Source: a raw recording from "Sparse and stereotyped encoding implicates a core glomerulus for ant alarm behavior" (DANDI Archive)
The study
The authors image the antennal lobe, the brain's first smell centre, in living ants during single odours (alarm pheromones, general odorants or paraffin oil control). They ask how alarm pheromones are represented across glomeruli, and how alike this is between individuals.

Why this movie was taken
It is one of many recordings, from the general odorant experiment. A 55-day-old worker (line B; ObirOrco-QF2, 15xQUAS-GCaMP6s, ie1-DsRed) received 48% ethylpyrazine from 2.3 to 7.3 s. Olfactory sensory neuron axons carry GCaMP6s, brighter when calcium rises. Right lobe; up lateral, right anterior, though the picture may be rotated or mirrored. Left panel: fluorescence, dim planes brightened. Right panel: rise over the first two volumes, black 0% or less to white +417%; falls are not shown, and movement or depth drift can cause speckle, patches or bright edges. Each frame is a maximum projection of 8 of 33 two-photon planes (35-140 µm deep, 15 µm apart), so depth is lost. 40 frames, about 1.2 s apart, 0 to 47.18 s; 0.385 µm per pixel. Sideways movement was cancelled; bleaching was not corrected.

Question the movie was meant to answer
Does calcium in the antennal lobe change around the ethylpyrazine stimulus, and if so where, when and for how long?

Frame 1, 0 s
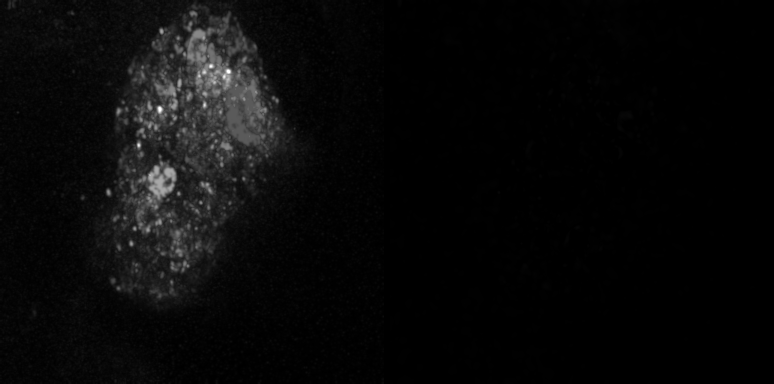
The antennal lobe is at rest, about 2 s before the odor arrives. Olfactory sensory neurons in the antenna send their axons here, and in insects generally, axons carrying the same odorant receptor converge on one or a few glomeruli, where they synapse onto projection neurons and local interneurons. Clonal raider ants have roughly 500 glomeruli, so an odor can be encoded by which ones become active. When a receptor with its co-receptor Orco binds odor, the neuron depolarizes and fires, and calcium enters its terminals through voltage-gated channels. GCaMP6s, driven from the Orco promoter, reports that presynaptic input, not the lobe's output.

The labelled axons fill an elongated lobe, with a compact bright cluster on one flank, a broad smooth area near the opposite edge and many small puncta. This unevenness probably combines axon density, GCaMP6s expression and resting calcium; some puncta could be axon swellings or autofluorescent granules. Resting brightness therefore does not show which glomeruli are active. The change map is nearly blank, with only faint arcs and patches, but this frame helps define its own baseline, so that blankness is expected. The test is whether ethylpyrazine recruits a few glomeruli or many, and for how long.

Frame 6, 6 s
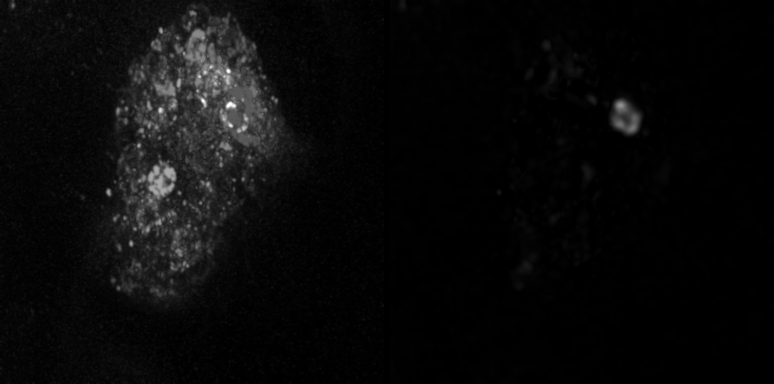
Ethylpyrazine is now strongly driving sensory axons in what looks like a single glomerulus, beside or overlapping the broad smooth area. Its terminals are unchanged at 2 and 4 s, form a faint partial ring at 5 s and a complete, much brighter one at 6 s, with calcium signal up by roughly 200% or more. The lag of about 2.5 s after onset probably combines odor travel to the antenna with GCaMP6s's slow rise.

The ring suggests that the active terminals occupy the glomerulus's outer shell. In honeybees, sensory axons arborize mostly in this rim, leaving the core to other neurites, though projection could exaggerate the hollow.

Neighbouring puncta stay in place, so drift is an unlikely cause. A small arc beside the ring also brightens and could be an incoming axon or the edge of another glomerulus. Fainter patches elsewhere may be weak responses or depth drift. The compact bright cluster barely changes, so the response so far is sparse.

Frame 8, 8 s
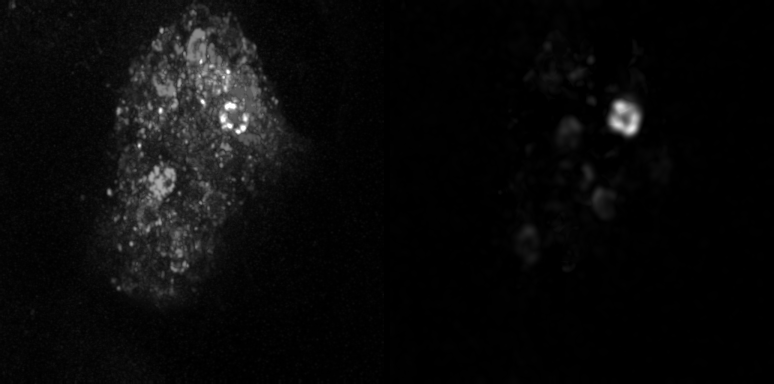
Sensory axons in the responding glomerulus keep gaining calcium although the odor has just gone off (7.3 s). Its ring rises steadily through 7 s and now exceeds roughly 300% at its brightest points, in the same place and with a dimmer core. Continued firing to lingering odor, slow calcium clearance and GCaMP6s's lag could all carry the signal past the valve closing; this frame cannot separate them. The bright beads along the rim fit clustered axon terminals around the core.

Several rounded, glomerulus-sized areas elsewhere in the lobe now brighten much more weakly, by about 20-55%. Some begin at 6-7 s, just behind the main ring, and they keep their places while the compact cluster and the rest of the lobe look almost the same as a few seconds earlier. That fits glomeruli whose receptors bind ethylpyrazine less well better than it fits an abrupt depth shift, although slow drift could shape some of them. The broad smooth area becomes harder to see as the ring and its surroundings brighten over it, so its fading is weak evidence of movement. The small arc beside the ring has not risen with it, so it is less likely to be an axon feeding this glomerulus.

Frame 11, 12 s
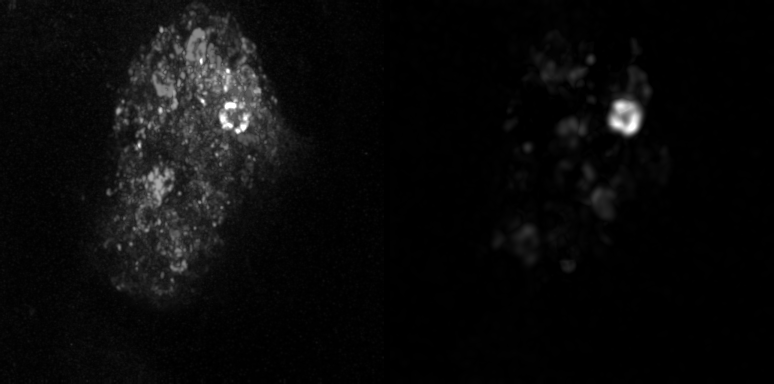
The strongly responding glomerulus holds its calcium high almost 5 s after the valve closed. Its ring climbs from 8 s, reaches the top of the map's scale at its brightest points by 10 s, and levels off at about 11 s without a clear fall by 12 s; the scale could hide some further rise. If the odor took about 2 s to reach the antenna, it also left late, but GCaMP6s typically decays over a second or two in other neurons. Slow sensor decay alone therefore fits a plateau poorly. Residual ethylpyrazine, perhaps still bound in the antennal hairs, probably keeps these receptor neurons firing; slow calcium clearance could add to it.

No other glomerulus approaches this strength. Several faint rounded areas, at most about a fifth as strong, keep their positions and levels from 8 to 11 s, as weakly activated glomeruli would. A dim crescent a little outside the ring grows from 8 to 11 s and then holds, perhaps a slower, weaker neighbouring response. At 12 s the compact cluster briefly loses part of its beaded outline and the main ring dips slightly, so a small depth shift probably occurs in that volume.

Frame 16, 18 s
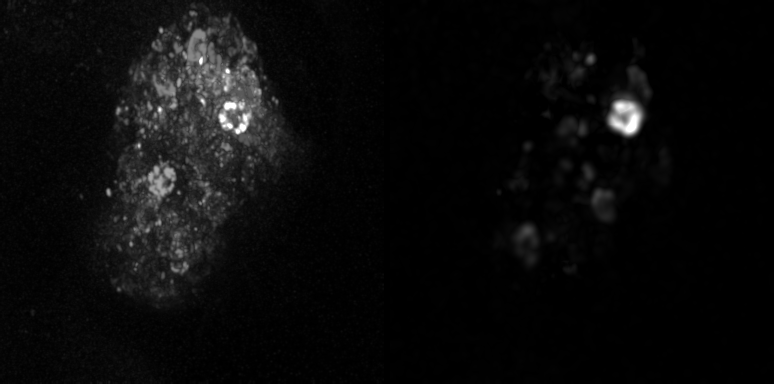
The ethylpyrazine-responsive glomerulus stays strongly active through 18 s, more than 10 s after the valve closed. Its axon terminals hold the same beaded ring and dimmer core, with no visible decay and perhaps a slight further gain in the rim, although the brightest points are at the top of the map's scale, which could hide a small rise. So long a plateau strengthens the case against sensor lag alone: these receptor neurons are probably still firing to odor lingering around or inside the antennal hairs, with little net adaptation. Slow calcium removal from the terminals remains possible.

The crescent outside the ring persists at a low, steady level, so brief flicker explains it poorly. Two rounded areas in the middle of the lobe also hold steady, at about 50% and 75%, roughly a seventh to a fifth of the main response. Some patches near one end of the lobe fade, while one toward the other end becomes a clearer faint ring. The compact cluster keeps its rounded, beaded form from 13 s onward, so the view is steady; these steady weak signals are therefore probably real input to less sensitive glomeruli rather than movement.

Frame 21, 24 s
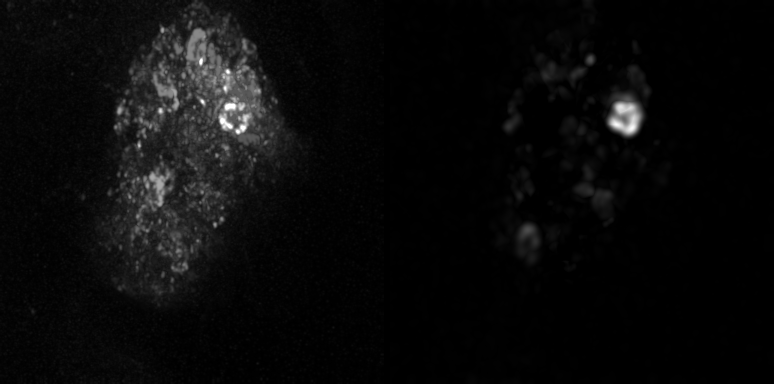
The ethylpyrazine-responsive glomerulus holds its sensory terminals at high calcium through 23 s, almost 16 s after the valve closed, with the same beaded ring and little or no decline. Such a long plateau still fits continued receptor firing better than sensor lag, though slow calcium clearance within the terminals is not excluded.

At 24 s the ring dims modestly in a single volume, but this is weak evidence that the neurons are shutting off. The compact cluster abruptly shrinks and loses its beaded outline in the same volume, and weak patches appear or change shape across the lobe, so the brain probably shifted in depth. True decay should continue over the next volumes and leave the cluster intact.

The faint ring toward the far end of the lobe survives this shift, consistent with a weakly responding glomerulus. The crescent beside the main ring dims and the mid-lobe patch changes shape, so their status is less certain.

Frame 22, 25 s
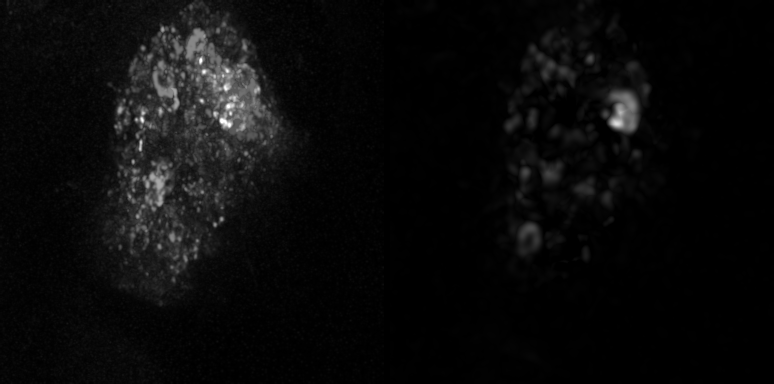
The brain has probably moved again in depth, so the sensory axons of the ethylpyrazine-responsive glomerulus are now seen in a different slice, still at raised calcium. Within one volume the beaded ring becomes a dimmer C-shaped band, its formerly dark core is partly filled, and one edge stays bright. Fading calcium should dim the terminals while preserving their arrangement. Here the arrangement changes, the compact cluster loses its earlier form and an elongated, hooked profile becomes prominent across the lobe. The fall in signal therefore cannot be read as the end of the response, though some real decay may be hidden within it.

The C-shaped band extends slightly beyond the old rim, where a faint haze hugged the ring at 24 s, so that haze was probably another level of the same glomerulus. The dim crescent farther out stays separate from the band, which fits a weakly active neighbour better.

The many new weak patches probably come from the shift, not newly recruited glomeruli. The far faint ring persists as a more complete outline, keeping it a candidate weak responder.

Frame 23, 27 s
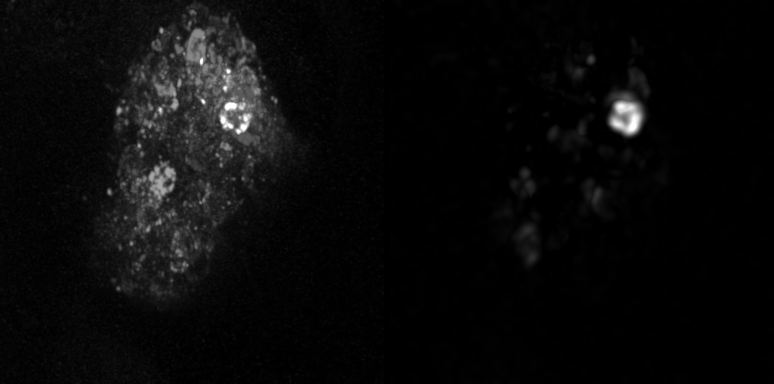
The ethylpyrazine-responsive glomerulus still holds its sensory terminals at high calcium, more than 19 s after the valve closed. Its closed, beaded ring and dimmer core return within one volume, again near the top of the map's scale. The compact cluster regains its rounded, beaded form and the elongated hooked profile is lost at the same time, so the brain has probably moved back toward its earlier depth. The dimming at 24-25 s was therefore mostly motion rather than receptor neurons shutting off. Continued firing to retained odor remains the likelier cause, with slow calcium clearance still possible.

Most of the weak patches seen at 25 s have faded, as expected if the shift created them. The outer crescent is clear again with a dark gap from most of the rim, while a thinner haze still hugs the ring; the crescent may be a weakly active neighbour and the haze another level of the main glomerulus. The far ring is now only a blurred patch, so its case as a weak responder is less secure, although the depth may not be fully restored.

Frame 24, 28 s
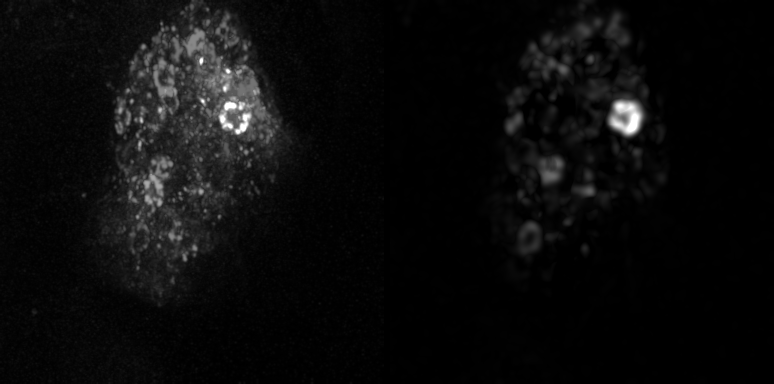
The ethylpyrazine-responsive glomerulus keeps its sensory terminals at high calcium more than 20 s after the valve closed. Its beaded ring is as strong as at 27 s and its core is still dimmer, so these receptor neurons show no sign of recovering yet.

The rest of the lobe probably shifted in depth again. In one volume the compact cluster loses its rounded form, hollow profiles appear along the lobe's edge and weak patches spread through much of the lobe. So many glomeruli joining at once, 20 s after the odor, is unlikely. The main ring survives this shift, unlike the one at 25 s, perhaps because the brain moved less or in the other direction.

The far ring returns as a clear oval outline just as the depth changes, having blurred when the earlier depth returned. I earlier took its survival through the shifts as support for a weak responder, but its visibility may instead depend on depth. The outer crescent blurs into the patches that now surround it, at about the same strength, so it cannot be judged in this view.

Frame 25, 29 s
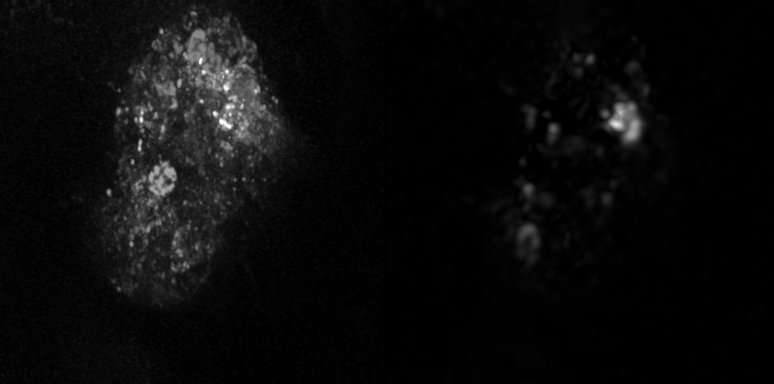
The ethylpyrazine-responsive glomerulus still holds raised calcium in its sensory terminals almost 22 s after the valve closed, but the view of it has changed again. Within one volume its beaded ring breaks into a few separate lobes, its core partly fills and its peak signal drops. Receptor neurons falling silent should dim the ring while keeping its layout, so another shift in depth is more likely, though some real decay could be hidden in it.

The compact cluster regains a rounded, beaded form just as the ring breaks up. I earlier treated an intact cluster as a sign of stable depth, but that test is too simple: the planes are scanned in turn, so movement can affect glomeruli at different depths unequally.

Most of the weak patches from 28 s vanish, supporting motion over recruitment. The far oval ring stays, now alongside a rounded cluster, so it remains a possible weak responder.

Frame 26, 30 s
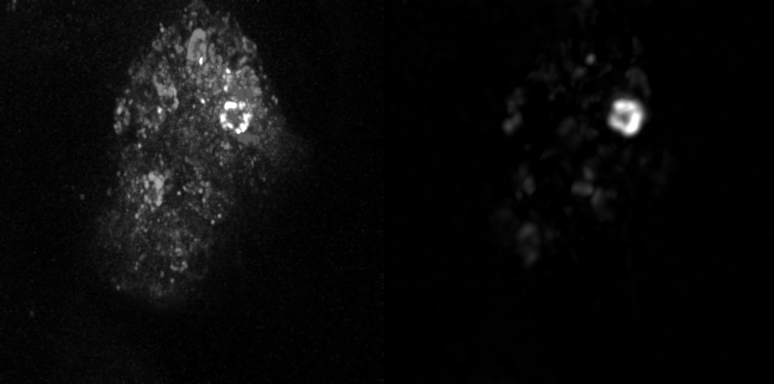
The ethylpyrazine-responsive glomerulus still holds its sensory terminals at high calcium, almost 23 s after the valve closed. Its closed, beaded ring and dimmer core return within one volume, again near the top of the map's scale at the brightest points. Receptor neurons that had fallen silent would need a second burst to do this, and no second odor pulse was given, so the break-up at 29 s was mostly movement, with little real decay hidden in it. Lasting firing to retained odor or slow calcium clearance could each sustain the signal, and this frame does not separate them.

The compact cluster loses its rounded form just as the ring returns, the reverse of 29 s, which supports movement affecting glomeruli at different depths unequally. The far oval ring fades to a blurred outline and the weak patches rearrange, so none of these yet qualifies as a secure second response.

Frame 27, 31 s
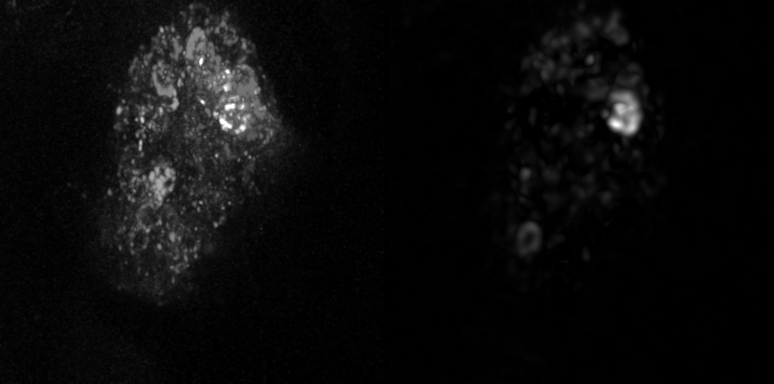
The ethylpyrazine-responsive glomerulus still holds high calcium in its sensory terminals about 24 s after the valve closed, but its ring has again given way to a different arrangement. Within one volume the rim dims unevenly and bright lobes fill much of the core, while one patch of rim stays near the earlier peak. Terminals falling silent would not brighten the core, so this is probably another depth shift. If the active axons form a shell, a cut nearer its cap would show terminals across the core. With planes 15 µm apart, a small glomerulus may be caught by only one or two, so even slight movement could do this.

As at 29 s, the compact cluster becomes rounded and beaded as the ring breaks up, and the far oval ring sharpens. This recurrence suggests that the brain is moving between similar positions, perhaps through muscle contractions or hemolymph flow. The far oval ring's tie to one position weakens its case as a responder, though a weakly active glomerulus visible only at that depth remains possible.

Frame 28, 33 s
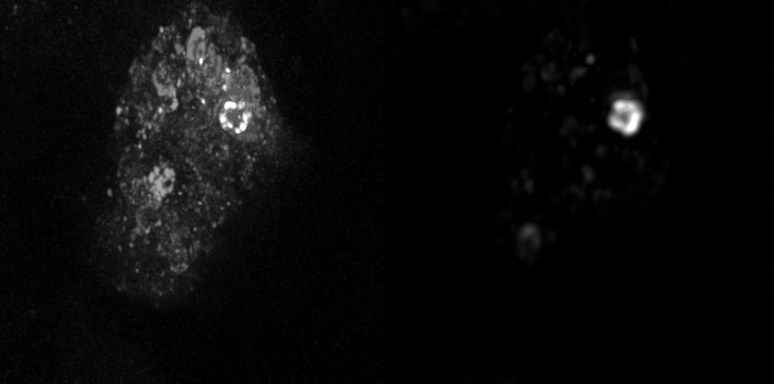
The ethylpyrazine-responsive glomerulus still holds its sensory terminals at high calcium, about 25 s after the valve closed. Its closed, beaded rim and dimmer core return within one volume, again near the top of the map's scale. With no second odor pulse, this recovery supports a depth shift at 31 s rather than terminals falling silent. The receptor neurons therefore show no clear recovery yet; firing to retained odor and slow calcium clearance both remain possible.

The compact cluster stays rounded and beaded as the ring closes, so the pairing I drew at 29-31 s, a rounded cluster with a broken ring, does not hold. The brain probably does more than toggle between two positions, and the sequentially scanned planes may catch different phases of its movement.

The far oval ring blurs into a partial arch, again changing shape with depth. The two weak areas in the middle of the lobe that held at about 50% and 75% through 23 s are now below 20%, and the outer crescent is less than half as strong. These weakly driven glomeruli may be recovering while the strong one is not, although this view does not fully match the earlier one. A haze again hugs the closed rim, as another level of the main glomerulus would. Only one glomerulus responds strongly.

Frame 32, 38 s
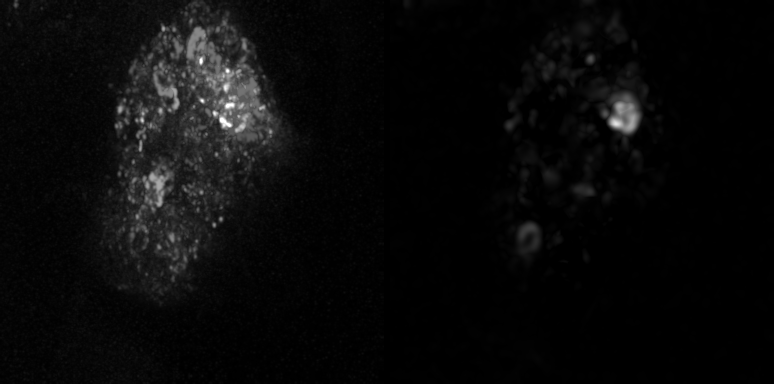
The ethylpyrazine-responsive glomerulus keeps its sensory terminals at raised calcium about 30 s after the valve closed, but it may be starting to recover. The lobe's layout is nearly the same at 34 and 36 s, with the compact cluster rounded and beaded both times, yet the closed ring is about 7% weaker at 36 s. The rest of the lobe does not dim between them, so bleaching is an unlikely cause. Slowing receptor firing, as retained odor clears, or slow calcium removal could produce such a decline, but so could a small remaining depth difference.

Weaker glomeruli have probably recovered further. At 34 and 36 s the lobe looks much as it did at 18-23 s, yet the two rounded areas in the middle of the lobe have fallen from about 50% and 75% to below 20%. Odor falling below the reach of less sensitive receptors, while still driving the most sensitive ones, would produce this difference.

The larger drop at 38 s is probably movement. In one volume the rim breaks up, bright lobes cross the core and the hooked profile sharpens while weak patches spread, much as at 25 s. The haze hugging the rim merges with the main glomerulus's outline, which favors another level of the same glomerulus; the outer crescent stays faint. The far oval ring sharpens with the shift, so it is still not a secure second responder.

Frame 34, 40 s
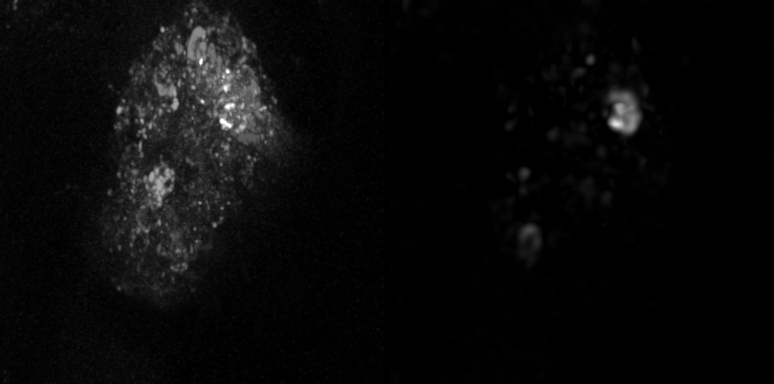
The ethylpyrazine-responsive glomerulus still holds raised calcium in its sensory terminals about 33 s after the valve closed. At 38 and 39 s the lobe is seen in nearly the same position, and the terminals are as bright or slightly brighter in the second volume. The slight decline at 36 s therefore gains no support here, although a gap of about a second is too short to rule out slow recovery.

By 40 s the brain has probably shifted in depth again: the compact cluster becomes rounded and beaded, and most weak patches fade or rearrange. The band that hugged the rim as a haze at 36 s now forms one side of it, curving around a bright lobe in the core. This continuity favors terminals at another level of the same glomerulus, but projection could also join an overlapping neighbour. The outer crescent is nearly dark and takes no part in it.

The far oval ring persists but blurs, and a small spot that strengthens beside the changing cluster is probably motion. Neither is a secure second responder.

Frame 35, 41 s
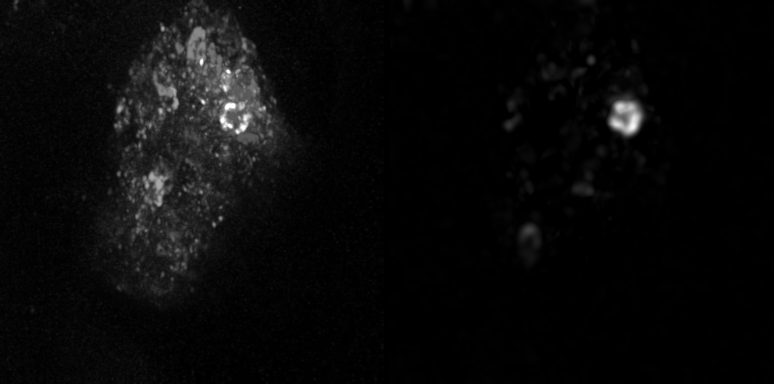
The ethylpyrazine-responsive glomerulus still holds high calcium in its sensory terminals about 34 s after the valve closed. Its closed, beaded rim and dimmer core return within one volume, with the brightest points again close to the top of the map's scale. With no second odor pulse, this is probably the brain moving back in depth rather than renewed firing. The ring as a whole is about as strong as at 36 s, so there is no further decline over 5 s, but it is roughly 15-20% below its level at 30 s, when the lobe lay in a fairly similar position. The rest of the lobe has dimmed by a few percent since then, so bleaching or depth could explain part of this and slow recovery the rest. Retained odor and slow calcium clearance remain the two candidate causes of the persistence.

The haze hugging the rim weakens as the rim closes. That fits terminals seen only at another depth, but it does not show whether they belong to this glomerulus or a neighbour.

The compact cluster loses its rounded form, and the weak patches rearrange, including new ones along the lobe's edge, as movement would cause. The far oval ring barely changes through this shift, so it remains a possible, unconfirmed weak responder.

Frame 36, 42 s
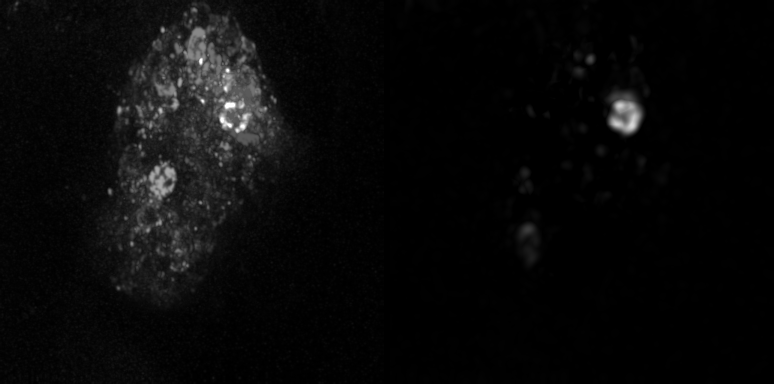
The ethylpyrazine-responsive glomerulus still holds high calcium in its sensory terminals about 35 s after the valve closed, but it may be recovering slowly. The compact cluster becomes rounded and beaded again and most weak patches fade, so the lobe now looks much as it did at 36 s. The beaded rim and dimmer core keep the same layout in both views, yet the ring is about 13% weaker, after a fall of about 7% between the matched views at 34 and 36 s. The rest of the lobe is equally bright at all three times, so bleaching does not readily explain it. Fading odor or slow calcium removal would, though a small depth difference within the glomerulus remains possible.

The haze hugging the closed rim strengthens a little. My 41 s reading, that it fades as the rim closes, was therefore too simple; it may follow depth independently of the rim. The outer crescent stays nearly dark.

The far oval ring changes little through a second consecutive shift, which modestly helps its case as a weak responder without confirming it.

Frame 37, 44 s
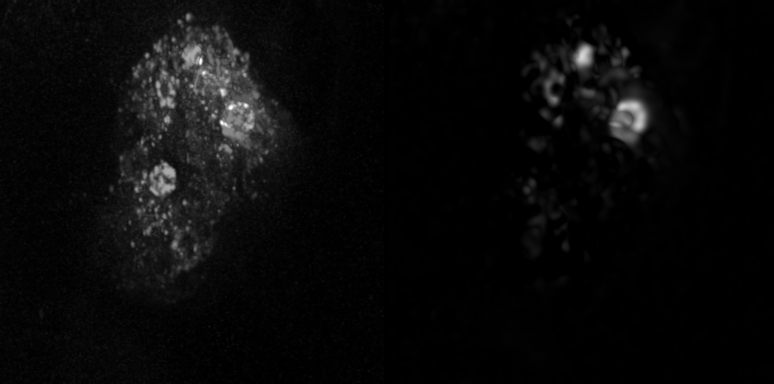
The ethylpyrazine-responsive glomerulus still holds raised calcium in its sensory terminals more than 36 s after the valve closed, but the brain has probably made another large move in depth. Within one volume its closed rim becomes a thick C on one side, while dimmer signal fills the core and extends beyond the opposite edge. Terminals recovering from the odor would fade in place rather than rearrange, so this is not evidence that firing has stopped, though some decay could be hidden.

A compact spot near one tip of the lobe becomes as strong as the C, and weak patches and a partial ring appear around it. In the fluorescence, that end of the lobe also changes layout, with a rounded cluster replacing an elongated one, so a shifted glomerulus explains the spot better than new recruitment 36 s late. The compact cluster stays rounded throughout, again a poor guide to depth elsewhere.

The far oval ring largely fades, undoing the modest support I gave it at 42 s.

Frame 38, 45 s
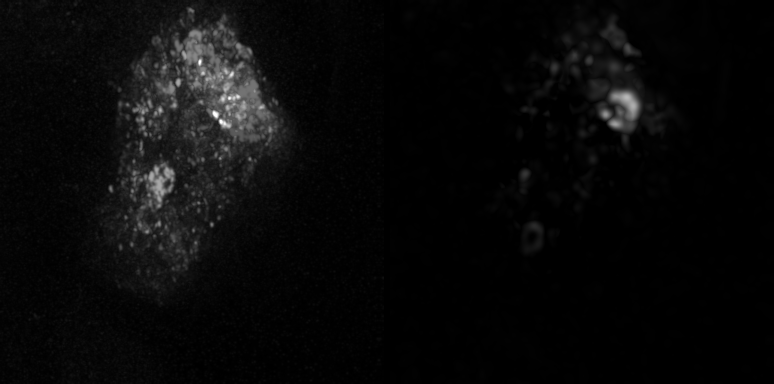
The ethylpyrazine-responsive glomerulus still holds raised calcium in its sensory terminals almost 38 s after the valve closed, as the brain probably shifts partway back in depth. A thick, beaded C persists on one side, slightly dimmer than at 44 s. The diffuse signal opposite it gives way to two compact lobes that nearly close the ring around a partly filled core. This rearrangement fits a new cut through the same terminals better than falling calcium, although the small drop could hide some decay.

The strong spot near the lobe's tip and the partial ring beside it both vanish within one volume, while the broad smooth area returns in the fluorescence. This supports the 44 s reading that the spot was a shifted glomerulus rather than late recruitment.

The far oval ring returns as a faint, closed outline. Its repeated loss and return with depth leaves it an unconfirmed weak responder, so only one glomerulus remains secure.

